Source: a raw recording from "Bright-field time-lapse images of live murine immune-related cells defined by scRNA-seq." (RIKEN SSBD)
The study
The depositors filmed single live mouse cells in bright field, then isolated each with an automated cell picker and assigned its type by single-cell RNA sequencing. One set covers three cell lines (T cell, leukemia, hematopoietic progenitor), the other primary blood cells (CD4+ T, CD8+ T and B cells).

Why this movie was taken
It is one of many recordings in a collection pairing each cell's label-free appearance over time with its sequenced type. It was not chosen for any event and may be uneventful. This cell was typed as the T cell line; the three lines were apparently imaged as a mixture (inferred from the file name). No treatment or control is recorded; medium, temperature and substrate are unknown. Greyscale transmitted light, 20x objective, one focal plane; there is no reporter, and brightness is optical contrast that depends on focus. 30 frames, 1 min apart, 0 to 29 min. The field is 32 x 32 µm, enlarged 4x from 100 x 100 pixels (0.08 µm per pixel as shown), so fine detail is limited. The crop appears re-centred on the cell in each frame, so travel across the dish cannot be read.

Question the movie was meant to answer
What do the shape, outline and internal texture of a live cell of this type look like over half an hour, and do they change?

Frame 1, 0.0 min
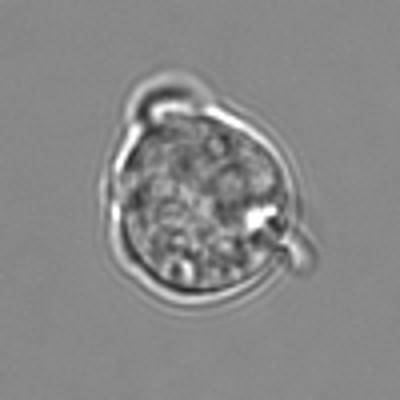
This T cell line cell is keeping a rounded, unpolarised body about 14-15 µm across while its surface pushes out locally, so it looks structurally intact but mechanically active. In lymphocytes generally, a thin actomyosin cortex under the plasma membrane holds the cell round against internal pressure. Where that cortex weakens or detaches, cytoplasm can inflate a bleb, and new actin then rebuilds beneath the membrane and pulls it back. Actin polymerisation can also push out ruffles or lamellipodia.

Here the cell carries a smooth, dome-like cap about 6 µm wide that lacks the granular texture of the body, which fits a bleb filled with organelle-poor cytoplasm. On another flank, a small knob projects beside a strongly refractile spot; this could be a second protrusion, a membrane fold, or attached debris, and one frame cannot decide. The mottled interior probably combines nucleus, mitochondria and vesicles, with a few ring-like bodies that may be vacuoles or lipid droplets. No nuclear boundary can be traced with confidence.

The continuous, sharp outline argues against a lysed cell, though blebbing can accompany motility, stress or early apoptosis. The recording tests which fits: motile or healthy blebs should retract and re-form over minutes, whereas apoptosis should bring shrinkage and fragmentation.

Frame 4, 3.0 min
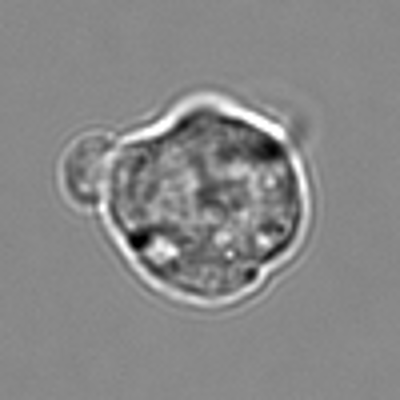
The T cell is remodelling its cortex within about a minute, so its protrusions are short-lived. By 1 min the smooth cap is no longer distinct and the body is briefly elongated, with granular cytoplasm filling the end where the cap had been. The opposite knob shortens and is gone by 2 min, making a retractable protrusion more likely than the attached debris I allowed for earlier. Rolling or a focus change could hide it too.

A blurred lobe then appears on a neighbouring flank, and by 3 min a rounded bulge about 4 by 6 µm stands there, joined to the body by a narrower base. Its round shape fits a pressure-driven bleb, and its faint texture suggests some cytoplasmic content has entered. A broad hump and a notch elsewhere suggest uneven cortical tension, probably from local actomyosin contraction. Refractile granules also shift position, consistent with cytoplasmic flow or rotation. The body has neither shrunk nor fragmented, which favours dynamic blebbing over advanced apoptosis but does not exclude stress.

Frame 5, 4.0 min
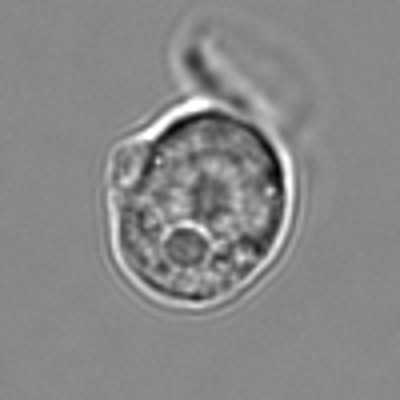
The T cell is pulling in one bulge while extending a different kind of protrusion, so its cortex is still being rebuilt minute by minute. The lobe that stood out on a narrow base now projects far less and lies almost flush with the outline, still separated from the granular body by a dark curved border. That fits a bleb being drawn back by newly assembled actomyosin, though cell rotation could also tuck it over the body. The notch has smoothed out too.

From the adjacent shoulder, a blurred extension now reaches roughly 7-8 µm, with a faint, broad veil beside it. Its thin, sheet-like form suggests an actin-driven ruffle or lamellipodium lifted out of focus rather than a pressure-filled bleb; a faint blur there at 3 min may have been its start.

A sharply rimmed, smooth disc about 4 µm wide has also appeared within the cell outline. It could be a large vacuole, or a bleb seen end-on. It is several times wider than the 0.2-1 µm quoted for T cell macropinosomes (PMC6954116), so freshly swallowed fluid is an unlikely explanation. The body remains whole, still favouring an active cell over a fragmenting one.

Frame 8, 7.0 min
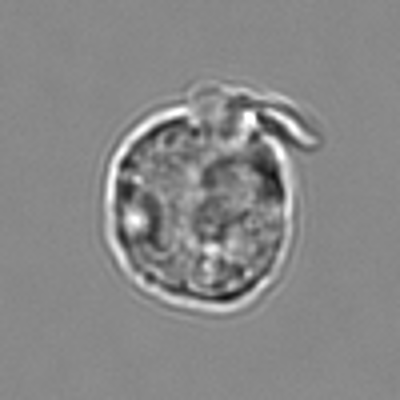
The T cell briefly polarises and then rounds up again, so its cortex can reorganise the whole body as well as make local bulges. By 5 min the body has stretched to about 20 by 13 µm, with a smooth cap at one end in place of the blurred extension. Fine hair-like processes stand on the flank where the lobe had been; they are probably filopodia, microvilli or retraction fibres. This resembles the front-rear asymmetry of crawling lymphocytes, but travel cannot be read here. By 6 min the body has shortened, probably because actomyosin tension spread around it again.

At 7 min the rounded cell, about 15 µm across, carries a thin curved flap projecting roughly 6 µm beside a pale knob about 3 µm wide. The flap suits an actin-supported ruffle seen edge-on, the knob a small bleb. The sharp disc is no longer recognisable after 4 min, which weakens the idea of a stable vacuole, although it may have left focus. With no fragmentation or sustained shrinkage, motile-type remodelling remains likelier than apoptosis.

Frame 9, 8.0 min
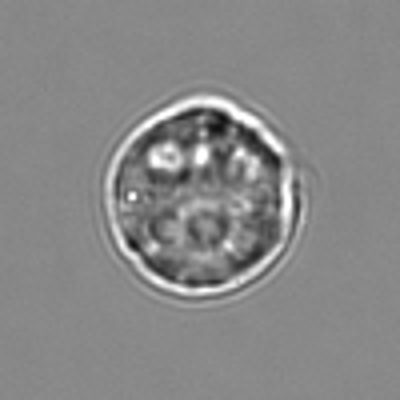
The T cell has taken its protrusions back in, or turned them out of view, and returned to an almost smooth sphere. Within one minute both the curved flap and the pale knob are gone, and the body is still about 15-16 µm across. If this is real retraction, the flap's actin probably disassembled while cortical actomyosin pulled the knob flush; rotation could also have carried both over the body. One flank is flattened between two slight corners, with a very faint arc just outside it. The arc may be a thin remnant veil or a new shallow bleb, though optical fringing could contribute.

The interior has rearranged too: refractile bodies, one a ring about 2.5 µm wide, now lie across one half, and a dark-rimmed disc about 3 µm wide sits deeper. The bodies may be vesicles or lipid droplets, the disc a vacuole or nucleolus. Such a wholesale change in a minute favours rotation or a focal shift over new organelles. The intact outline and unchanged size still argue against apoptotic breakdown.

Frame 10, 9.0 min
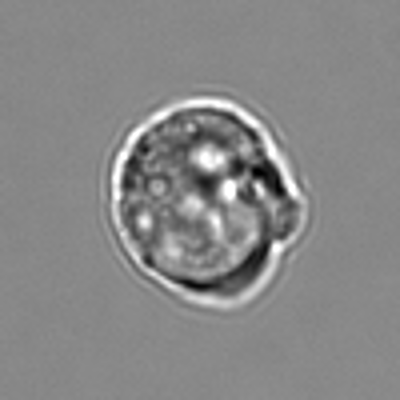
The T cell has begun pushing out its surface again only a minute after looking almost smooth, so the quiet sphere was a brief pause. A knob about 2-3 µm deep and 4 µm wide now projects from one flank. Beside it, across a sharp notch, the outline has swollen over a smooth crescent up to about 3 µm deep.

The crescent lacks granules and follows a rounded inner border, as expected if membrane lifted from the cortex and organelle-poor cytosol flowed in while the old cortex held the organelles back. That border could instead be the nuclear edge, and a broad lamella is also possible. The notch probably marks where membrane stayed anchored or the cortex contracted.

The refractile bodies have swung together by roughly 45-60° in this minute, so the cell has probably turned, although cytoplasmic flow or tilt could contribute. If the surface turned with them, the flank that was flattened and edged by a faint arc at 8 min has been carried to where the crescent now stands, rather than to the knob. The arc may therefore have been the crescent's start, and the knob need not have grown from it. The body remains intact and about the same size.

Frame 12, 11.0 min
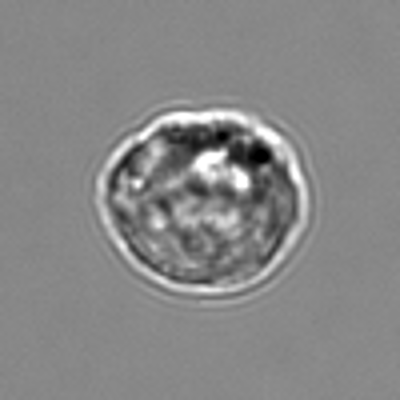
The T cell has drawn in both protrusions over about two minutes, completing another cycle of outgrowth and recovery. By 10 min the knob is only a shallow bump about 1 µm deep and the crescent has narrowed, with fine dark lines running parallel to its inner border. By 11 min textured cytoplasm almost reaches the membrane there. This order fits a bleb in which new actin assembled under the membrane and myosin pulled it back; the lines could be successive cortical layers or membrane folds, though optical fringes could mimic them. The border's disappearance makes a nuclear edge less likely, unless the nucleus has moved against the membrane.

Two large refractile bodies keep much the same spacing throughout and turn only modestly by 11 min, so rotation alone poorly explains the lost protrusions. The flank beside them has flattened and become gently scalloped, leaving the cell about 17 by 15 µm, perhaps through local cortical contraction. It remains whole.

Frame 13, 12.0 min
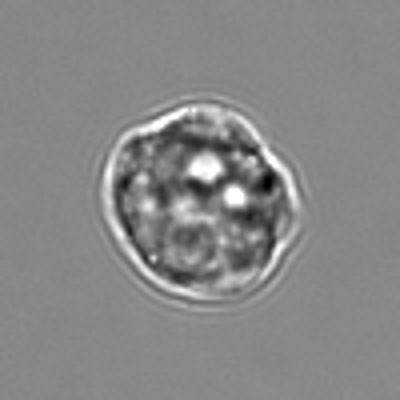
The T cell has reversed the flattening of its scalloped flank within a minute, pushing out a broad, low dome about 9 µm wide between two shallow indentations. A dark band crosses the dome's base with mottled cytoplasm beyond it. A bleb that filled with cytoplasm and a blunt actin-supported lobe both fit. The band could be residual cortex, a membrane fold or shading from focus. The indentations probably mark cortex that stayed tense while the membrane between them gave way.

On the neighbouring flank, a smooth crescent just over 1 µm deep bulges past a clear inner border, more like an early bleb.

The two large refractile bodies keep roughly their spacing but have turned by about 15-20°, so modest rotation accompanies the reshaping. They now look rounder and more separate, and a ring about 4 µm across is clearer deeper in the cell, probably through tilt or focus; vacuole or nucleolus remains open. At about 15-16 µm across, the cell is rounder again, with no sign of breakdown.

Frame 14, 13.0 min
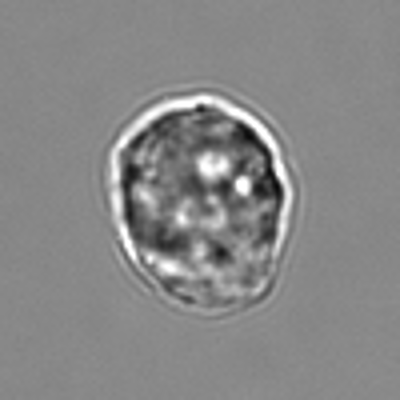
The T cell has smoothed one side and begun extending the other, so its cortical activity has shifted across the body within a minute. The dome's bounding indentations are gone and the neighbouring crescent is no longer distinct, leaving a continuous arc. That fits cortical tension evening out there, though focus or tilt could contribute.

At the pole opposite the refractile bodies, a broad cap about 10 µm wide and 3 µm deep now rounds off the cell, taking it to about 17 by 14-15 µm. The cap holds mottled cytoplasm and has a fainter rim than the rest of the cell, as a thinner lobe or one at another height might. Contraction elsewhere probably pushes cytoplasm into it; a filled bleb and an actin-supported lobe both remain possible.

The refractile pair has turned only about 10°, so in-plane rotation cannot account for the new shape. The 4 µm ring is no longer recognisable, leaving its identity unresolved. Nothing suggests fragmentation.

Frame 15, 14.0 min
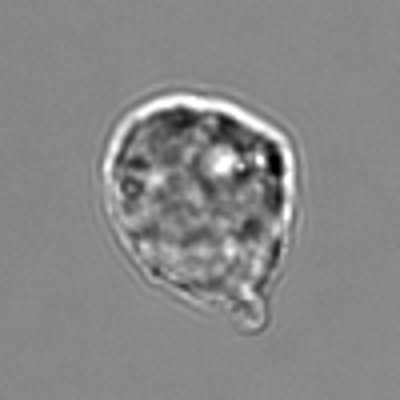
The T cell has narrowed its broad cap to a much smaller protrusion, concentrating outgrowth at one corner of that pole. The flanks beside it have drawn in and straightened, leaving a tapered body that ends in a knob about 3 µm wide and 3 µm long, pinched at its base, so the cell now spans about 19 µm including the knob. Cortical contraction around the pole probably squeezed the cap down and either pushed cytoplasm into the knob or left it as a remnant. A small bleb fits its rounded tip and necked base. Migrating T cells also carry a knob-like uropod at the rear, but without travel the front and rear cannot be assigned.

The refractile pair keeps its roughly 3 µm spacing but has turned by about 35-40°, more than in the previous minute, while the pole has shifted less. Cytoplasmic flow or tilt therefore probably adds to any whole-cell rotation. The broad body remains intact, so one knob is not evidence of apoptotic fragmentation.

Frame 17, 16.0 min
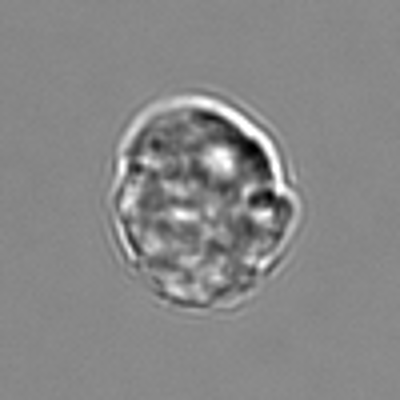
The T cell has pulled its terminal knob back into the body and shifted outgrowth to its flank, continuing its cycle of brief protrusions. By 15 min the pinched knob has become a low, broad corner about 4-5 µm wide, and by 16 min that pole is a rounded dome. Widening of the neck as the knob shortens suggests its contents flowed back, probably under renewed cortical tension; a lasting uropod now looks less likely.

At 16 min a lobe about 2 µm deep swells from one flank below a sharp notch, with a shallower dent roughly opposite. The lobe could be a bleb or an actin-supported fold. The paired dents hint at a contractile band around the cell, but this is a guess.

The larger refractile body stays nearly in place while its partner is no longer distinct, so tilt or organelle movement is likelier than simple in-plane rotation. An oval ring about 3.5 µm wide appears only at 15 min, its identity still open. The cell remains whole, about 17 by 15 µm.

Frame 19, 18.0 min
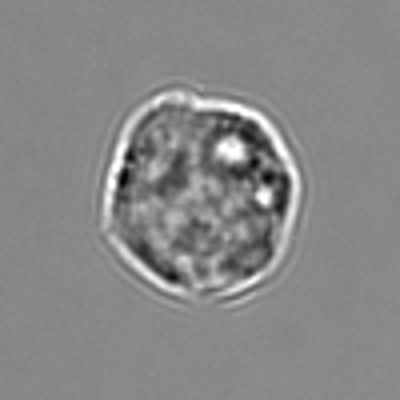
The T cell has evened out its cortex again, taking in the flank lobe over two minutes. At 17 min the lobe is shallower but its notch remains; by 18 min that side is a smooth arc, and the opposite dent has also gone. Both dents disappearing suits relaxation of the contractile band I guessed at, but cortical tension redistributing more generally explains it equally well. The large refractile body stays within about 1 µm of its place, so in-plane rotation is a poor explanation, although tilt or focus could contribute.

A compact refractile spot now remains near the former notch. Because it outlasts the fold, it is probably a vesicle or lipid droplet, perhaps the missing partner, though it sits about 4.5 µm from the larger body rather than 3.

New activity is modest: a bump about 3 µm wide and under 1 µm high, perhaps an early bleb or ruffle, and a straightened flank ending in a corner. The cell remains whole, about 16 µm across.

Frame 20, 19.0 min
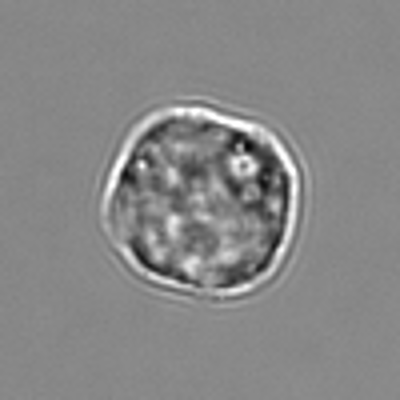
The T cell is in a relatively quiet phase, with its cortex drawing the body closer to a sphere. The small bump has gone, so it did not grow into a lasting protrusion, and the cell is now about 15-15.5 µm across. The flank beside the former bump has flattened and dips slightly, perhaps through local contraction. The sharp corner of the earlier straightened flank has softened into a low, pale shoulder with a fainter rim, which could be a shallow bleb or just tilted membrane.

The large refractile body has shifted by 1-1.5 µm and now shows as a ring about 2.3 µm wide with a dark centre, much like the ring at 8 min. A change in its depth or focus is likelier than a new organelle, and a vesicle or lipid droplet fits both appearances. A fainter ring lies about 2 µm away, while the compact spot has dimmed; either could be the former partner. The cell remains whole, without fragmentation.

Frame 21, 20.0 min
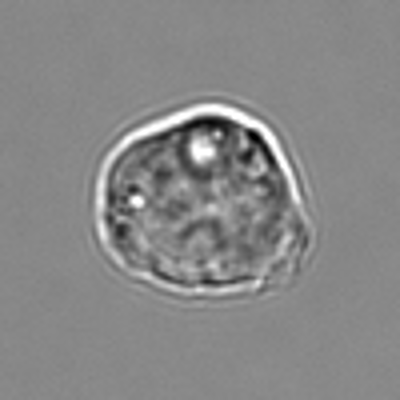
The T cell has left its quiet phase, raising a new protrusion while its body turns. A patch of edge about 6-7 µm long and 2-3 µm deep now projects from a formerly smooth flank, stretching the cell to about 17 by 15 µm. Its weak, broken rim and several fine internal lines fit a thin, folded sheet, so an actin-driven ruffle is likelier than a smooth, pressure-inflated bleb. Wrinkled membrane on a collapsing bleb remains possible.

The large refractile body and a second bright spot near the far side of the cell have both swung the same way, by roughly 30-50°, and the flattened flank appears to have turned with them. Whole-cell rotation therefore explains much of this shift. This far-side spot lay about 8 µm from the large body at 19 min, so it is not the compact spot that sat by the former notch, which is no longer distinct. The far-side spot and the large body now lie closer together, about 6.5 µm apart, so tilt or cytoplasmic flow probably adds to the turn. The ring has become a solid bright body again, which supports a depth or focus change in a persistent organelle. The body remains unfragmented.

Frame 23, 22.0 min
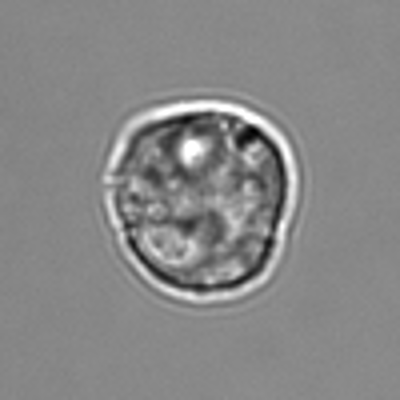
The T cell has resolved its folded protrusion in two steps and returned to a nearly round shape. By 21 min the wrinkled patch has become a smoother, broad crescent with a faint rim, bounded by a bright fold; by 22 min a continuous, sharp edge stands there. The intermediate swelling makes a simply collapsing bleb less likely. Instead, the ruffle probably flattened, or pressure smoothed its folds, before cortical actomyosin pulled the area flush. The large refractile body ends within about 1 µm of its 20 min position, so in-plane rotation does not explain the loss.

A fine line about 2 µm long now crosses the opposite edge, possibly a short filopodium or a membrane crease. The far-side bright spot dims at 21 min and is then lost among small ring-like bodies, consistent with depth or focus change. A bright-rimmed oval, about 4 by 3 µm, appears nearby; its identity remains open. The cell is intact, about 15 by 16 µm.

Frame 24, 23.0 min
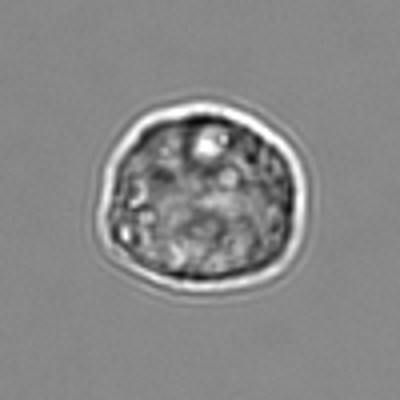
The T cell is redistributing cortical tension without raising a distinct bleb or ruffle. It has drawn in slightly along one axis and widened across it, from about 15 by 16 µm to 16.5 by 15 µm. The large refractile body has turned only about 15-20° around the cell, so in-plane rotation cannot explain this switch of long axis. Tilt could contribute, but contraction along one axis probably pushes cytoplasm sideways.

One lower flank has straightened toward a blunt corner, while the shallow dent on the opposite side has smoothed out. The fine line across the edge has gone, so it was brief: either a small filopodium that retracted or a crease that flattened or left focus.

The bright-rimmed oval is no longer recognisable, and a rounded body about 1.5 µm wide stands out elsewhere. Such rapid exchange favours organelles moving through the focal plane over formation of new ones. A refractile spot lies by the blunt corner, but I cannot confirm it is the earlier compact spot. The cell remains whole.

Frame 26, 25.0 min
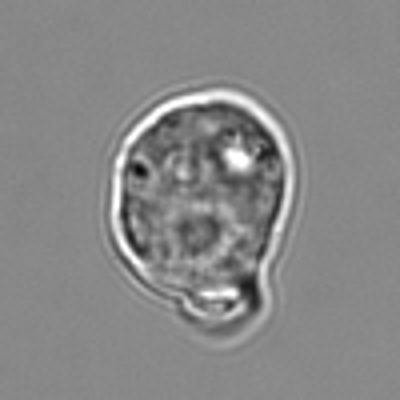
The T cell has concentrated outgrowth at one pole, first as thin membrane extensions and then as a broader lobe. At 24 min a finger about 2 µm wide and nearly 5 µm long projects beside a transparent, sharp-edged fold, while the body stays almost round. The finger could be a filopodium-like process or a sheet seen edge-on; the fold suits an actin-driven ruffle better than a pressurised bleb.

By 25 min a faint-rimmed lobe about 7 by 5 µm replaces them, and the body tapers into it, making the cell about 20 by 14 µm. A bright bar and curved folds suggest that the sheets folded together, perhaps enclosing fluid as in macropinocytosis, but no uptake is visible.

The large refractile body and the corner spot turn the same way by about 40°, so the cell rotates too; the spot's change from bright to dark probably reflects focus. A dark, rounded structure near the pole persists, so a nucleolus or vacuole remains plausible. The body is unfragmented.

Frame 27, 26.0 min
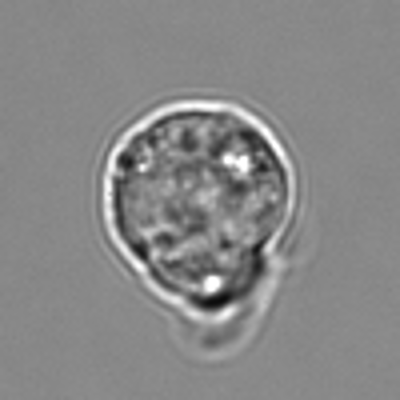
The T cell is separating its polar lobe into a granule-filled body and a thin membrane sheet. The inner fold seen at 25 min has given way to a sharp, continuous body edge, and mottled cytoplasm now reaches it, about 2 µm further toward the pole. Beyond it lies a pale veil about 9 µm wide and 3 µm deep, wrapping part of the flank. Its faint rim and lack of granules fit an actin-supported ruffle or lamella, perhaps out of focus, though a shallow bleb is possible. Rear contraction may have pushed cytoplasm into the lobe's base.

The bright bar has been replaced by a compact spot about 1.5 µm wide just inside the edge. A closed macropinosome is possible, but the spot is wider than the 0.2-1 µm quoted for T cells (PMC6954116) unless blur enlarges it; a rounded fold or an organelle entering focus fits as well.

The large refractile body holds its place but now appears double, so in-plane rotation is minor and focus or tilt probably changed. The dark, rounded structure near the pole is no longer recognisable. Similar rings have already come and gone in this half of the cell, at 12, 15 and 25 min, so one body such as a nucleolus drifting through focus is likelier than a structure that has been lost. The cell remains unfragmented.

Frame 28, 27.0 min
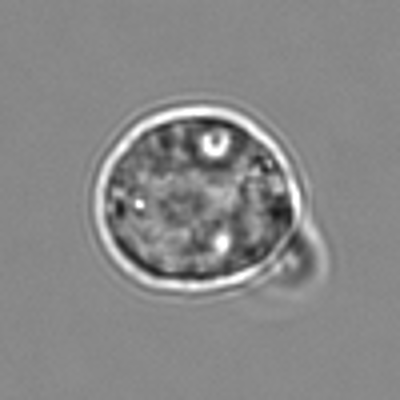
The T cell has rounded its tapered pole and gathered the membrane veil into a smaller fold while turning as a whole. The body is now a smooth oval, about 16 by 15 µm, so cortical tension has probably drawn the pole's cytoplasm back. The veil has become a lobe about 5 µm wide and 3 µm deep, with a clearer rim, a small internal streak and a faint skirt beside it. This fits a ruffle folding or retracting, although a small bleb remains possible.

The large refractile body and the spot on the opposite side have swung the same way by about 25-40°, and the protrusion by about 55°. Rotation, rather than new outgrowth, therefore explains much of the protrusion's apparent move; the remainder probably reflects the veil drawing in from one side. The large body is again a ring, as at 19 min, consistent with tilt or focus.

A compact spot, probably the polar one, now lies about 3 µm inside the edge. If so, an internal vesicle or organelle is likelier than a surface fold, but macropinocytosis is unproven. The cell remains whole.

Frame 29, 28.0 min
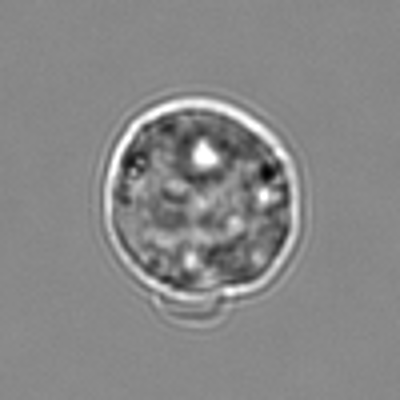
The T cell has rounded further, and its active membrane now occupies a different part of the surface. The folded lobe is gone from its former corner. A low, flat-topped flap about 6 µm wide and 2-3 µm deep stands roughly 60° farther around the cell, while the large refractile body stays within about 1.5 µm of its place. Simple in-plane rotation therefore cannot explain the whole move. The lobe may have retracted as a new flap formed, or the ruffle may have travelled along the edge; tilt could add to either.

The flap's clear interior and nested, faint contours suit a thin fold of membrane, probably actin-supported, although a shallow bleb remains possible. The continuous body edge beneath it, with granules held inside, suggests that the cortex there is intact.

A spot that may be the possible macropinosome now lies near the flap, but its identity is uncertain. The large body has changed from ring to solid again, consistent with focus or tilt. The body, about 15.5 by 16 µm, remains unfragmented.

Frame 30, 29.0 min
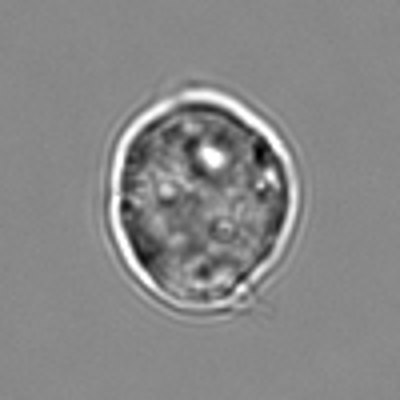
The T cell has advanced its body into the space the flap occupied, so the filming ends with the cortex still active. The clear flap is gone, and mottled cytoplasm now fills a rounded pole there. The body has lengthened to about 17.5 by 15 µm. Contraction across the narrower axis probably pushed cytoplasm under the thin sheet, although the flap may simply have retracted as the pole bulged. Beside it, at the former notch, a small bright fold and a faint process about 2 µm long remain, perhaps a retraction fibre or filopodium.

The large refractile body and the spots near the side edge have shifted slightly in opposite directions around the cell, so flow or tilt is likelier than rigid rotation. The possible macropinosome cannot be identified, leaving uptake unproven.

Over 29 min the cell repeatedly formed and lost protrusions, usually within minutes, without fragmentation, and its outline area over the last 5 min is within about 5% of that over the first 5 min. That favours a viable cell with a dynamic cortex over apoptosis, although mild stress cannot be excluded. No front-rear shape lasted more than about 3 min. In cultured cytotoxic T cells, polarised cells migrate while rounded ones do not (PMC7028084), so sustained crawling is unlikely here, although travel cannot be measured.

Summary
The T cell line cell keeps a rounded body while its cortex locally yields, extends and recovers. In cells generally, pressure can inflate blebs where membrane detaches from the cortex, actin pushes out ruffles, and actomyosin pulls membrane back; both protrusion types are inferred here from shape.

A smooth cap and a knob present at 0 min were gone by 1-2 min, and a necked bulge stood out at 3 min. The cell stretched to about 20 µm at 5 min and was nearly spherical at 8 min. A knob and granule-free crescent rose at 9 min and were largely gone by 11 min. A polar cap narrowed to a knob at 13-14 min and was reabsorbed by 16 min. After a quieter spell at 18-19 min, a folded sheet appeared at 20 min and was lost by 22 min. Thin sheets and a lobe formed at 24-25 min; the resulting veil gathered into a fold, and by 29 min body cytoplasm filled the space of a later flap. Rotation probably contributed at 9, 20, 25 and 27 min, by roughly 25-60° in one or two minutes.

Blebs elsewhere expand in about 10-30 s and retract over 1-2 min (PMC4632591). One frame per minute therefore catches a bleb only once or twice, and bulges in successive frames may be different blebs.

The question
The movie answers partly. The cell is round to oval, usually 15-17 µm across, with a sharp outline and mottled, granular interior. Its shape and outline clearly change: protrusions at 0, 9 and 16 min contrast with smoother edges at 8, 19 and 23 min, and elongation at 5, 14 and 25 min is reversed within minutes. Internal texture also changes, but depth, focus and rotation prevent a clear separation of organelle movement from viewing angle. No nuclear boundary was traced confidently. A dark ring 3-4 µm wide does recur in one half of the cell, at 8, 12, 15, 17 and 25 min, and is probably a nucleolus drifting through focus; in another recording of this line a similar disc sits inside a rounded, nucleus-like body.

Outline area at the end is within about 5% of the start and nothing fragments, which favours viability without excluding mild stress. No polarised shape lasted, so sustained crawling is unlikely. Three other recordings of this line also show rounded cells with bumps or caps that change within minutes, while one leukemia line cell stayed drawn out on a dark, necked knob and one progenitor line cell was smaller and smoother. These few cells cannot establish what separates the lines.

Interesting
1. Smooth, granule-free bulges (9 min) and thin, folded sheets (20, 24-28 min) suggest that the cell uses both pressure-driven and actin-driven protrusion. Confidence is moderate. In primary T cells, lowering Arp3 weakens the cortex and replaces lamellipodia with blebs (PMC7028084), so this line may sit nearer that switch. Membrane and F-actin reporters, with separate myosin II and Arp2/3 inhibition, would test this: Arp2/3 loss should remove the sheets and increase the bulges.

2. A large refractile body can be followed with reasonable confidence from about 8 to 29 min, alternating between solid and ring-like. Most larger protrusions after 12 min lie about 105-180° around the cell from it (13-15, 20-21 and 24-28 min), but the 16 min flank lobe lies only about 75° away and the 12 min dome rose on its own side. It may be a lipid droplet or vesicle, and could mark a hidden polarity axis. Persistence is fairly likely; the axis is speculative. Lipid, lysosome and centrosome labels in 3D, with protrusion angles measured across many cells, would test both.

3. Folding sheets at 24-25 min precede a compact spot at 26 min that may lie deeper at 27 min. T cells do take up fluid by macropinocytosis (PMC6954116), but confidence is low here because the spot, about 1.5 µm wide, exceeds the 0.2-1 µm quoted there and its identity is later lost. Fluorescent dextran uptake with a membrane label in fast 3D imaging would show whether fluid is enclosed.

